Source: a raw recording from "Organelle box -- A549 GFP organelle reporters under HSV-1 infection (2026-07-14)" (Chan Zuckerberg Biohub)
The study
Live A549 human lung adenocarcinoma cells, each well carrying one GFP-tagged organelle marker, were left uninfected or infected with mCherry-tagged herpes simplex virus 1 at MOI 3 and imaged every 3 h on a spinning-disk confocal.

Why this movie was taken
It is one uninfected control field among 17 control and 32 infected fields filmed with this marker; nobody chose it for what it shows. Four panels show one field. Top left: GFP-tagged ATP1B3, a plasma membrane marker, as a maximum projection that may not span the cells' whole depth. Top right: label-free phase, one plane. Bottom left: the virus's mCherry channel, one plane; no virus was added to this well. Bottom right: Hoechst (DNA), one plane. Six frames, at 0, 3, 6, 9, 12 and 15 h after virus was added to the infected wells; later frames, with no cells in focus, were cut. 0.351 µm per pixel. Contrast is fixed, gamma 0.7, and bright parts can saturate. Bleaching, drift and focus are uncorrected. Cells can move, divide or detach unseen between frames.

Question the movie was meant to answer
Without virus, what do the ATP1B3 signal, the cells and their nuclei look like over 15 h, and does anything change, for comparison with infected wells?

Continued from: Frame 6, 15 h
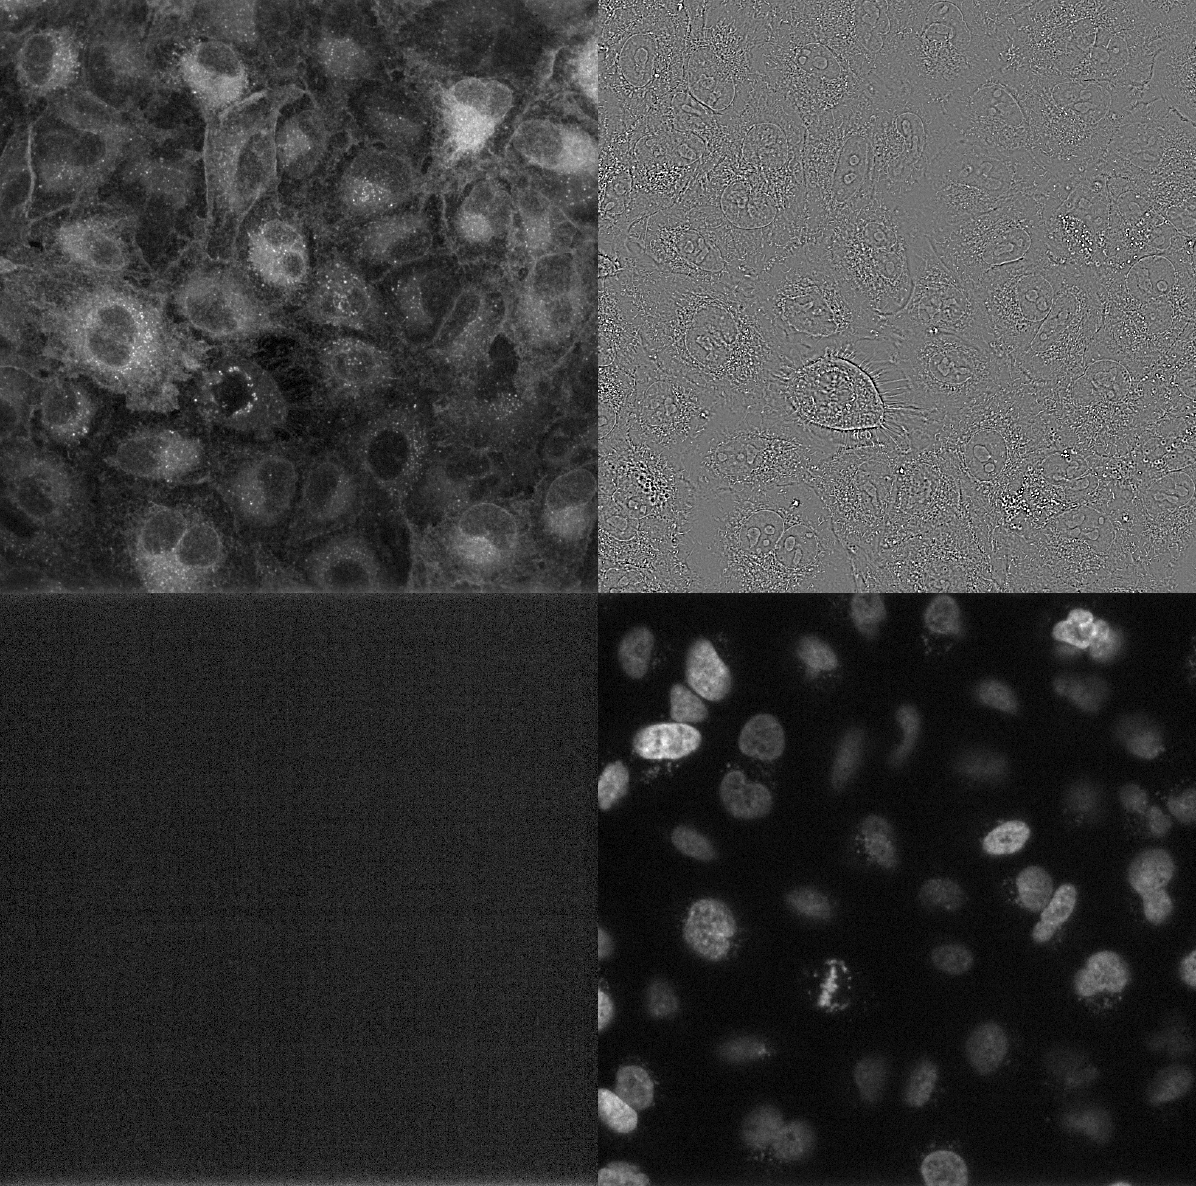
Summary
These uninfected A549 cells turn a patchy layer into a nearly continuous one by dividing, spreading and migrating. ATP1B3, a Na⁺/K⁺-ATPase subunit, marks their surfaces, contacts, protrusions and intracellular puncta. At 0 h one cell is in metaphase and another is probably in early mitosis; by 3 h both figures have gone, and a bilobed-nucleus cell has become two cells with lobed nuclei. An anaphase cell at 6 h gives two interphase nuclei by 9 h, when another cell is in probable prometaphase. At 12 h several cells are in or just leaving mitosis. By 15 h the multilobed cell that was in prometaphase has probably made two daughters, further nuclear pairs have appeared, and one cell is in metaphase. Nuclei in view rise from roughly 33 to 52, although migration and focus contribute. Dividing cells contract onto retraction fibres, probably keeping adhesions that help daughters re-spread. Neighbours advance into the gaps: bare area falls steadily from about 26% of the field at 0 h to 15% at 6 h, 7% at 9 h and 2% at 15 h. ATP1B3 contact lines lose contrast mainly between 3 and 6 h, while juxtanuclear signal stands out in some cells by 15 h.

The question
The movie answers this partly. Without virus, most nuclei stay smooth, uncondensed ovals, interrupted by mitosis (0, 6, 9, 12 and 15 h) and by a persistent minority of indented or lobed nuclei (from 0 h). Cells spread, divide and close gaps, and I saw no clear death. mCherry stays at background in every frame. ATP1B3 outlines cells sharply at 0 and 3 h; by 6 h fine contact contrast is about a quarter lower and then holds level to 15 h. Two other uninfected fields, one in another well, also lose contrast over the first 6 h, so this drop belongs to control behaviour or imaging. Whether it is real redistribution is unresolved, because flattening, projection depth, focus and bleaching could contribute. Rounding, condensation or juxtanuclear ATP1B3 alone therefore cannot indicate infection. One field sampled every 3 h cannot give their frequencies.

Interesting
First, misshapen nuclei coexist with proliferation. A bilobed-nucleus cell at 0 h is probably two daughters by 3 h, each with a lobed nucleus; these stay uncondensed while the cells move about 38 µm apart by 12 h. A different, multilobed cell enters mitosis at 12 h and probably divides by 15 h, and a third pair of young nuclei is lobed at 12 h. Chromosomal instability could pass lobed nuclei to daughters, or DNA dye and light could cause segregation errors, as shown for SiR–Hoechst [PMC10509460]. That they are two cells is fairly sure, the cause unknown. Imaging H2B and lamin every 5 min, with and without Hoechst, would test it.

Second, Hoechst and ATP1B3 puncta ring the metaphase chromosomes at 15 h, and Hoechst puncta ring condensed chromosomes at 0 h. In other cells the spindle sits in a zone free of endomembranes [PMC9066052], which could exclude endosomes or lysosomes; the rings are clear, but their identity is only probable. LAMP1, Rab and tubulin markers, with a no-Hoechst control, would test it.

Third, juxtanuclear ATP1B3 is strong in some cells as the layer fills, notably in the probable daughters at 15 h, although some cells were already as bright at 0 h. Post-mitotic Golgi reassembly, crowding or increased endocytosis could explain it. I am only moderately sure of the pattern and unsure of its origin. Full z-stacks with Golgi markers, surface labelling and matched densities would distinguish these.

